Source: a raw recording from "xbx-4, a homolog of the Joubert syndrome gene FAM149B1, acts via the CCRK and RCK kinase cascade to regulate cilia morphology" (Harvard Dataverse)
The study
The authors film GFP-tagged XBX-4 in sensory cilia of live wild-type and dyf-18 mutant worms, in AWA, amphid and phasmid neurons. DYF-18 is the worm's CCRK kinase. The deposit also holds kymographs and particle velocity measurements.

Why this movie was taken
It is one of several AWA recordings in dyf-18(ok200) mutants, to set beside wild type. All recordings were deposited, including those the authors filed as not moving or discarded, so particle movement should not be assumed. The field is a live worm head. Grey is XBX-4::GFP, expressed from a gpa-4-derived AWA promoter (promoter and tag order inferred from the file name); dendrites and tissue autofluorescence can also appear. Single plane, one channel (488 nm), 512 x 512 px, 0.133 µm per pixel; 282 frames, 0.302 s apart, 0 to 84.9 s. Each frame averages three raw frames. No stimulus is recorded; age, immobilisation and body orientation are unknown. Contrast is fixed with gamma 0.51, so bright spots may clip; there is no bleach correction. The stack was probably motion-aligned: shifting black edges and whole-image jumps or rotations can be artefacts.

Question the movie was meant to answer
Where is XBX-4::GFP in AWA cilia of a dyf-18 mutant, and does any of it move along them; if so, in which direction and how fast?

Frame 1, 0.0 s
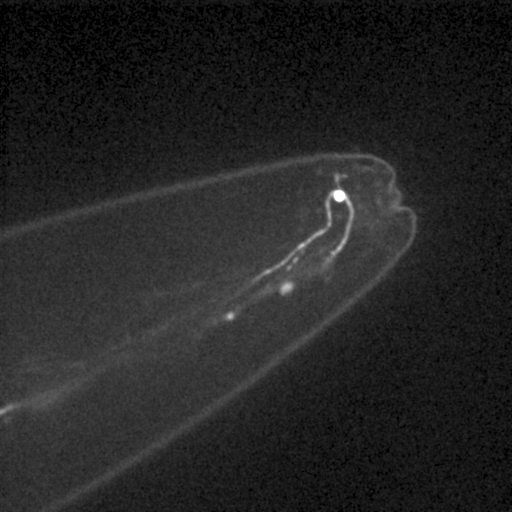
The system is AWA, a paired olfactory neuron that sends a dendrite from its cell body to the nose, where it ends in a cilium. In wild-type worms the AWA cilium is a branching arbor that detects odorants such as diacetyl. Ciliary proteins enter at the base, and intraflagellar transport carries cargo out on kinesin-2 and back on dynein. DYF-18/CCRK helps set axoneme form: earlier work found elongated, poorly branched AWA cilia without it, with altered motor localization. The experiment asks where XBX-4::GFP sits in such cilia, and whether it rides this transport.

In this worm, XBX-4::GFP fills two smooth, mostly unbranched processes that meet at a clipped, intensely bright accumulation about 8 µm behind the nose. They curve back, one for about 20 µm and the other for about 9 µm, while a short forked stub points toward the body wall. This simple shape fits the known mutant phenotype. The accumulation could be a swollen ciliary base or cargo piled up at a tip or bend, so I cannot yet assign dendrite, cilium or transport polarity. Faint tracks and two posterior bright bodies probably belong to dendrites or the partner AWA. Small beads dot the processes; one frame cannot say whether they move.

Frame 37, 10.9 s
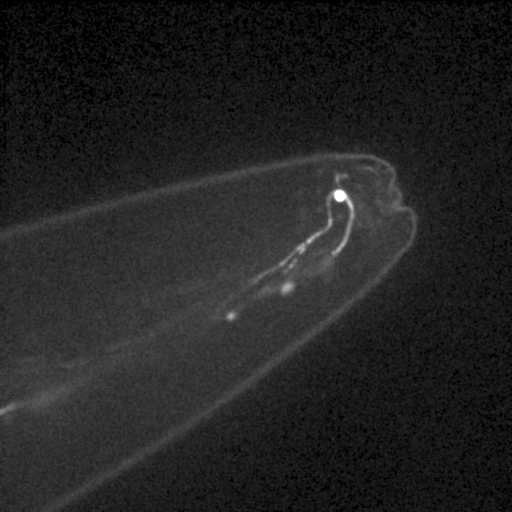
XBX-4::GFP travels along both AWA processes in a continuous stream of trains, while the processes hold still. In the shorter process the trains all run toward the accumulation, at about 0.7 µm/s; one bright train takes from 2 to 12 s to get there. In the longer process they run away from it, at about 0.7 µm/s over the first 8 µm and faster further out, near 1.7 µm/s. The changing beads at 10.9 s are therefore new trains replacing old ones. Opposite flow in two neighbouring processes, with the accumulation and bends in place, rules out head motion.

The simplest reading is one path: kinesin-2 probably carries XBX-4 from the rear end of the shorter process, through the accumulation and out along the longer one. Elsewhere in *C. elegans* cilia, slow kinesin-II and faster OSM-3 share this work and OSM-3 alone drives the quicker distal stretch [PMC3555962], so the acceleration could be a similar handover, although tilt of the process also alters apparent speed.

The dots beside the longer process also move outward, at about 1 µm/s, and a fainter run returns along the same row at about 3 µm/s (3.5-8 s), fast enough to suggest dynein.

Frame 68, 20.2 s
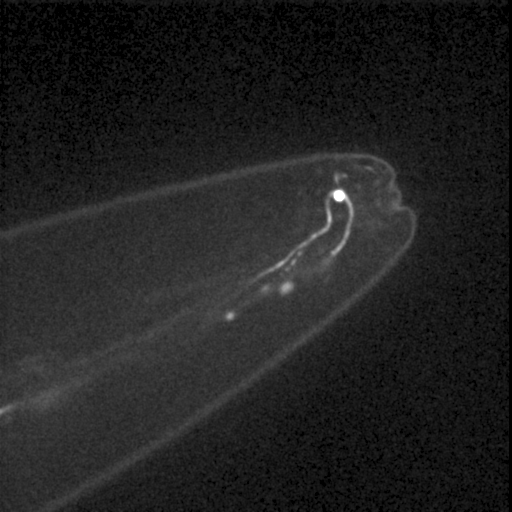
XBX-4::GFP keeps streaming outward through the longer AWA process, and its beads thin out because a gap between large trains is passing. The stretch behind the accumulation is relatively empty from about 10 to 16 s; the earlier bright trains have meanwhile moved outward at about 0.7 µm/s and sped up beyond it. A broad, bright cluster then leaves the accumulation at about 16-17 s and occupies the first 4 µm or so by 20.2 s. XBX-4 export from this end is thus uneven, with large trains separated by sparse intervals.

A rapid return run starts near the visible far end of the longer process at 19.3 s and heads toward the accumulation at about 2.9 µm/s, several times the outward speed there near the accumulation. This asymmetry fits dynein-driven return.

The row of dots beside the process looks similar from moment to moment only because trains succeed one another: each dot moves outward at roughly 1 µm/s. The shorter process goes on delivering trains toward the accumulation at about 0.7 µm/s. The accumulation stays clipped, so its own gain and loss cannot be read.

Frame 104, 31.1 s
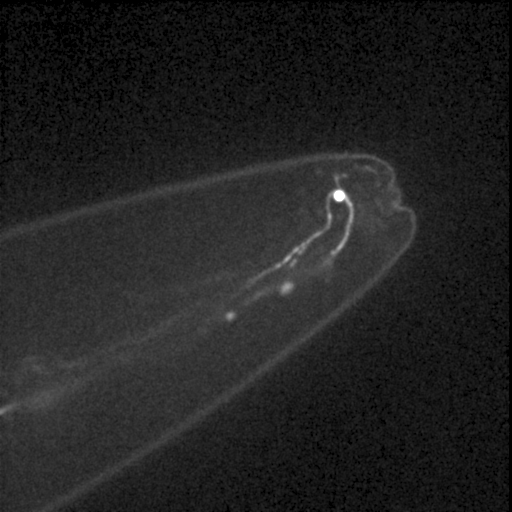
XBX-4::GFP in the large cluster moves out along the longer AWA process and reaches a fork about 9 µm from the accumulation. The cluster advances at about 0.7 µm/s and arrives near 28 s, giving the bright patch where the dotted row meets the shaft around 27.5 s. From there its material continues along both routes, as dots on the side row and faster trains on the outer shaft. The few dots just beyond the fork at 31.1 s are its leading parts.

This continuity shows that the row is a true branch of the same process, since trains pass from the shaft into it. The branch hardly moves sideways, so its changing length and beading reflect the cargo it carries at each moment, with focus affecting mainly its rear.

A return run also passes along the branch toward the accumulation from about 22 to 25 s, at about 2.8 µm/s, crossing the outward trains. Traffic is therefore two-way on this branch, though the outward stream carries much more XBX-4. The shorter process continues to feed trains toward the accumulation at about 0.7 µm/s.

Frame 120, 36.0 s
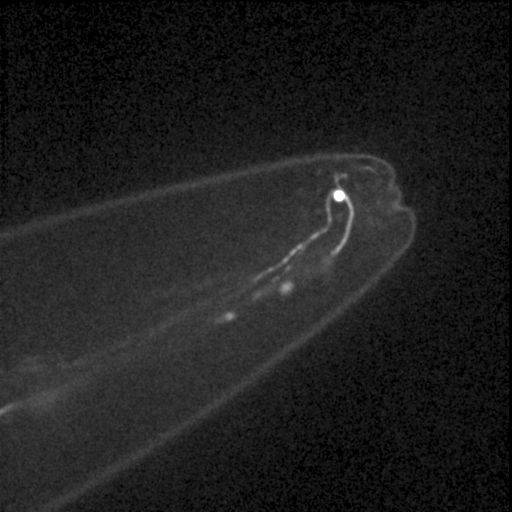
XBX-4::GFP moves both ways along the branch, and its traffic shows that the branch extends past the rearmost bright body. Large dots just beyond the fork at 31.1 s move outward at about 1 µm/s, so by 36.0 s they form a beaded line separate from the shaft. Further out, another outward train reaches the bright body at about 34.5 s and passes it; the short trailing extension at 36.0 s is that train continuing beyond. The body itself stays in place, so it is probably a stationary XBX-4 pool on or beside the branch.

A bright return run comes the opposite way. It leaves the visible far end, about 5 µm beyond the body, at about 32.5 s, just as a fainter outward train arrives there. It crosses the outward train at the body and is the dim spot ahead of it at 36.0 s, travelling at about 2.4 µm/s. Arrival and departure at the same place suggest that material turns round at a ciliary tip, with a switch from kinesin-2 to dynein, although the motors themselves are not labelled.

The longer shaft and the shorter process keep carrying trains as before.

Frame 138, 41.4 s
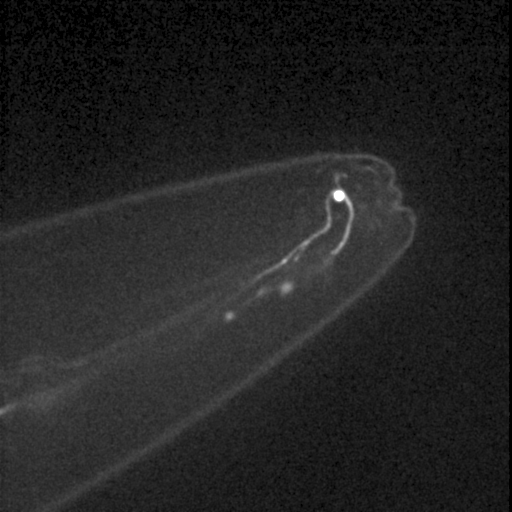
XBX-4::GFP in the bright return run travels the length of the branch and joins the main shaft. It moves toward the accumulation at a nearly constant 2.4-2.5 µm/s, passes the fork at about 39.6-40 s as a bright patch, and is about 5 µm from the accumulation by 41.4 s. Steady speed over more than 20 µm since leaving the far end fits processive dynein transport; it is too fast for the outward, kinesin-like trains beside it.

The two or three dots just behind the fork at 41.4 s are different particles, moving outward. They enter the branch as the return run leaves it, so the row seems to advance toward the nose and then recede while two streams pass through each other. No flexing of the branch is needed, as its course stays fixed. The rear bright body loses its trailing extension because the outward train there has moved on.

On the outer shaft, a bright train begins a faster outward run beyond the fork at about 40 s. The shorter process continues to send trains toward the accumulation at about 0.7 µm/s, so delivery and return proceed together.

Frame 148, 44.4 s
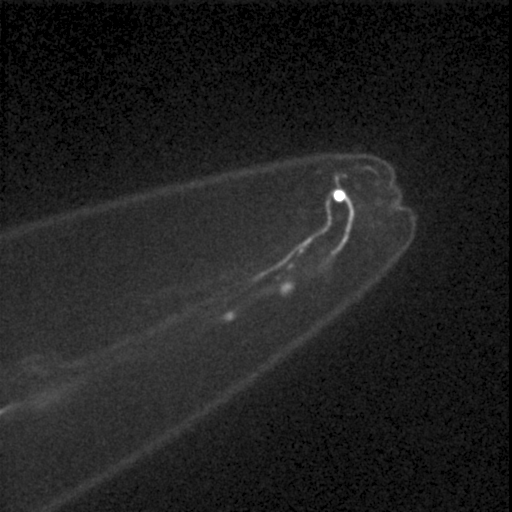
XBX-4::GFP from the bright return run stops being separately visible about 4 µm short of the accumulation at 42 s, while outward traffic refills the branch. The run had held its speed until then; its material has probably been unloaded or merged with the outward stream on this stretch, rather than carried straight into the accumulation. A fainter return run follows along the branch between about 41 and 45 s, at about 3 µm/s.

The beads trailing obliquely behind the fork at 44.4 s are mainly outward trains. Their rear reaches about 3.5 µm further back than at 41.4 s, an advance of roughly 1 µm/s that matches outward transport on this branch. On the outer shaft, a bright train covers about 5 µm between 40 and 44.5 s, at about 1.3 µm/s, which explains why the patch near the fork has smoothed out.

Another bright cluster is just leaving the accumulation at 44 s. Outward XBX-4 therefore again comes in pulses, fed by the steady trains in the shorter process. The accumulation remains clipped and the forked stub keeps its shape.

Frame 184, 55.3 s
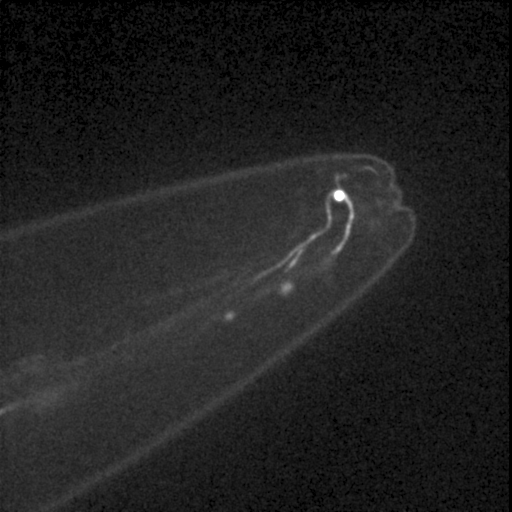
XBX-4::GFP moves from the accumulation out to the branch in one bright cluster, which meets a return run head-on at 55.3 s. The cluster leaves the accumulation at about 44-45 s, averages about 0.95 µm/s and is 12 µm out by 55 s, having passed the fork. A return run starting near the tip around 49.5 s, as an outward train arrives there, comes back at about 2.8 µm/s and reaches the same point. Their overlap makes the branch look like a nearly continuous short line at 55.3 s; the branch itself has not changed.

An earlier return run explains the closure near 50-52 s: it passes the fork at about 50 s at 2.7 µm/s and fades about 4 µm from the accumulation, where the run at 42 s also ended. Return trains thus seem to share a stopping zone on the proximal shaft.

The shorter process delivers several trains toward the accumulation at about 0.7 µm/s, which accounts for its beading. With at least one fork and a stub, the arbor is sparse but not unbranched, in keeping with DYF-18 promoting AWA branching through DYF-5 [PMC9391949].

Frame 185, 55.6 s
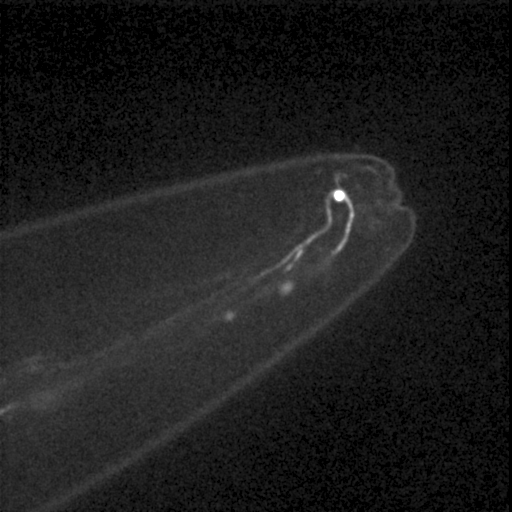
XBX-4::GFP in the branch separates within a single 0.3 s step because two oppositely moving trains have just passed each other. The front segment against the longer process is the return run, which moves about 0.8 µm toward the accumulation in this time. The bead behind it is the outward cluster, which moves only about 0.3 µm toward the tip. Together they part by about a micrometre per frame, so transport on one fixed branch explains the sudden break; neither flexing nor a focus change is required.

The trains cross without stopping, and each keeps its direction afterwards. They may use different microtubules, or different sides of the same ones, as shown for intraflagellar transport in some other cilia; the movie cannot resolve the tracks.

Trains in the shorter process advance by only about 0.2 µm in this step, so that process looks unchanged, as do the forked stub and accumulation.

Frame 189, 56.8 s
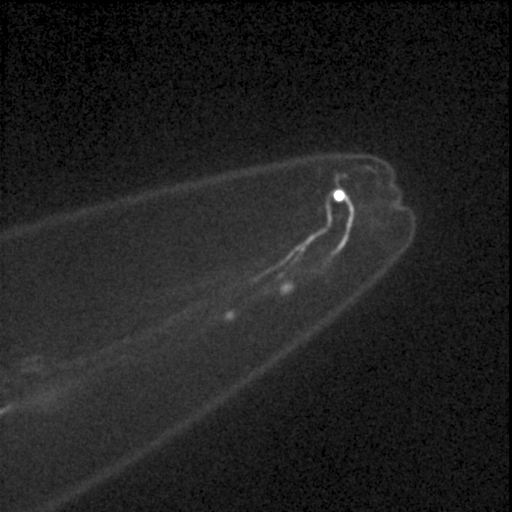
XBX-4::GFP in the return run leaves the branch and enters the main shaft. The run is the bright patch at the fork at 56.2 s, and by 56.8 s it lies on the shaft about 7.5 µm from the accumulation, still moving at about 2.7 µm/s. This passage makes the branch seem to close and reopen within 1.2 s, while its course stays fixed.

The bead behind the fork is a true outward run. It stays visible in every frame from 55.6 s, moving toward the tip at about 1.3 µm/s. It fades on the way, probably because the branch dips out of the focal plane toward its rear. Its speed suits kinesin-2 transport, whereas the return run is about twice as fast, as expected if dynein takes over.

Fresh, dimmer dots appear between the two as the next outward trains enter the branch. The shorter process still carries trains toward the accumulation, and its beading changes as they move; its length does not show real growth on this time scale.

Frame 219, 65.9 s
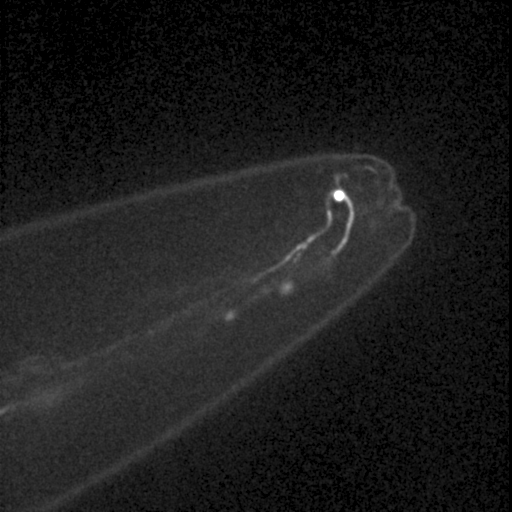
XBX-4::GFP brought back by the return run collects on the longer AWA process 3-4 µm from the accumulation, then sets out again toward the tips. The run arrives at about 58 s and halts, making the bright segment of 58-60 s about 1.6 times its usual level. From about 60 s a cluster moves outward from this place at about 0.8 µm/s, so the segment softens by 62.8 s. Earlier return runs also faded on this stretch. Returning XBX-4 probably switches back to outward trains here, well before the rear end of the shorter process, although mixing with trains coming through the accumulation could give the same picture.

A weaker brightening at the same place by 65.5-65.9 s suggests a site where XBX-4 dwells, perhaps a structural change in the axoneme or the bend itself.

Outward trains continue through the fork, giving the branch its beads, and the bright outward bead of 56.8 s has moved on into the dim rear part. The shorter process brings a strong train to the accumulation at about 61.5 s, at 0.7 µm/s. The accumulation stays clipped.

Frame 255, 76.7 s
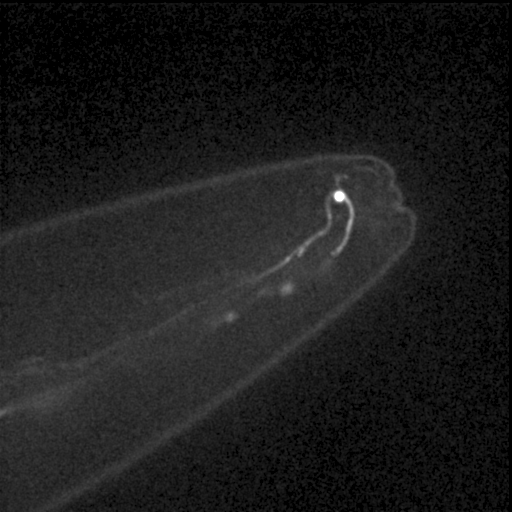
XBX-4::GFP held 3-4 µm from the accumulation is released as a cluster and carried to the fork. The segment is bright until about 69 s; its material then moves outward at about 0.8 µm/s, leaves that stretch dim, and arrives at the fork by about 76 s. The short spur against the shaft at 76.7 s is this cluster entering the branch. Dwelling at this place is therefore temporary and is followed by outward transport.

The cluster that left around 60 s is ahead of it: it passes the fork and runs along the outer shaft from about 67 to 70 s at about 1.7 µm/s, twice its earlier speed. Faster travel beyond the fork agrees with the first seconds of the movie and would fit more of the load being moved by a faster kinesin-2, although a tilted process could also change apparent speed.

The rear bright body regains a trailing extension because a new return run is approaching it from the tip, about 2 µm behind it at 76.7 s. The shorter process keeps delivering trains at about 0.7 µm/s, and the forked stub holds its form.

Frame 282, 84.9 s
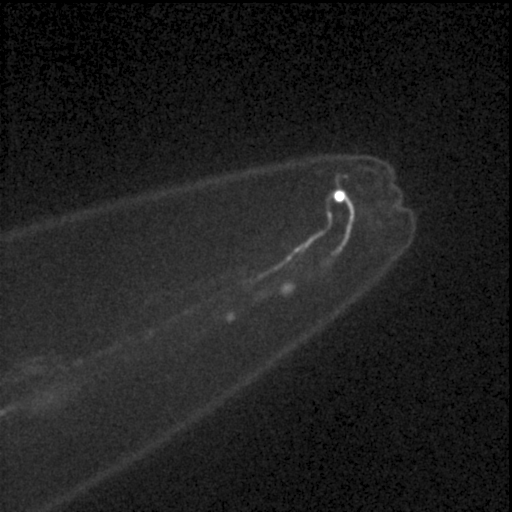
XBX-4::GFP makes another full exchange between the tip and the shaft. The return run passes the rear bright body at about 77 s and comes along the branch at 2.4 µm/s. On the way it crosses the outward cluster, which entered the branch at 76 s and moves at about 0.9 µm/s. The bead beside the shaft at 82.2 s is the return run, and it becomes the patch at the fork at 83.4 s. With both trains gone from its near part, the branch looks empty at 84.9 s.

The bright spot about 3.5 µm from the accumulation at 84.9 s has a different source from the one at 58 s: it is a small train that has just come out of the accumulation. Trains in the shorter process still run toward the accumulation at 0.7 µm/s.

Over 85 s the layout stays fixed while XBX-4 streams through it in a consistent pattern: forward in the shorter process, outward and accelerating in the longer one, and back in fewer, faster runs. The clipped area of the accumulation shrinks by about a quarter and other signals dim, probably through bleaching and focus.

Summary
AWA is an olfactory neuron whose dendrite ends in a cilium at the nose, where intraflagellar transport can carry proteins outward on kinesin-2 and back on dynein. Loss of DYF-18 elongates cilia in other work [PMC9391949], and this long, sparse arbor fits. XBX-4::GFP fills a shorter process (about 9 µm), an intense accumulation with a short forked stub, and a longer process that forks about 9 µm out; the layout holds for 85 s.

XBX-4 streams through this arbor throughout. Trains in the shorter process run toward the accumulation, about 16 per minute. Trains in the longer process run away from it, then along the outer shaft or the side branch. Large clusters leave at about 16-17 and 44-45 s. Fast return runs come back, notably at 32.5-42, 51-58 and 77-84 s. The apparent meeting and parting of branch and shaft comes from trains passing the fork, such as the crossing at 55.3-55.6 s; the branch does not measurably flex.

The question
Yes: XBX-4::GFP moves. It is concentrated at the accumulation and along both processes, the branch and the stub. In the shorter process it moves toward the accumulation at about 0.7 µm/s. In the longer one it moves outward at about 0.7 µm/s for 8 µm, rising to about 1.7 µm/s on the outer shaft and 0.9-1.3 µm/s on the branch. Return runs go at 2.4-3.0 µm/s and are fewer. These are speeds in the image plane, so tilted parts are underestimated.

Outward and return are probably kinesin-2 and dynein transport, with the ciliary base at the rear end of the shorter process. Train patterns in the shorter process reappear beyond the accumulation after the delay expected at 0.7 µm/s, which supports one continuous path. No base or motor marker is present, so polarity remains an inference. Return runs are not clear in the shorter process. Wild-type recordings show more branched arbors, but any effect of the mutation on speed needs matched wild-type measurements.

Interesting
1. The accumulation lies on the transport path, yet trains seem to pass through it. It is probably a bulge at a bend or branch point where XBX-4 builds up, not the ciliary base; in another *dyf-18* recording trains run from the matching rear end, past the bend, to an accumulation further along. Confidence is moderate. Co-image transition-zone and IFT markers with unsaturated exposure, and bleach the shorter process to see whether outward trains disappear.

2. Return runs on the longer process fade or halt about 3-4 µm from the accumulation (42, 52, 58 s), and a cluster leaves outward from that place after 58 s. Returning XBX-4 may be reloaded onto outward trains before it reaches the base. Confidence is high for the halt, low for the cause. Photoactivate XBX-4 at the tip and follow it with dynein and kinesin-2 markers.

3. Return runs leave the branch tip, about 5 µm beyond the rear bright body, as outward trains arrive (about 32.5 and 49.5 s). The CCRK pathway affects retrograde trafficking and tip turnaround in mammalian cilia [PMC8500422], so turnaround that still occurs without DYF-18 is worth measuring. Confidence is moderate, as the tip is dim. Compare tip dwell times and return frequency in mutant and wild type, imaging both with the tip in focus.

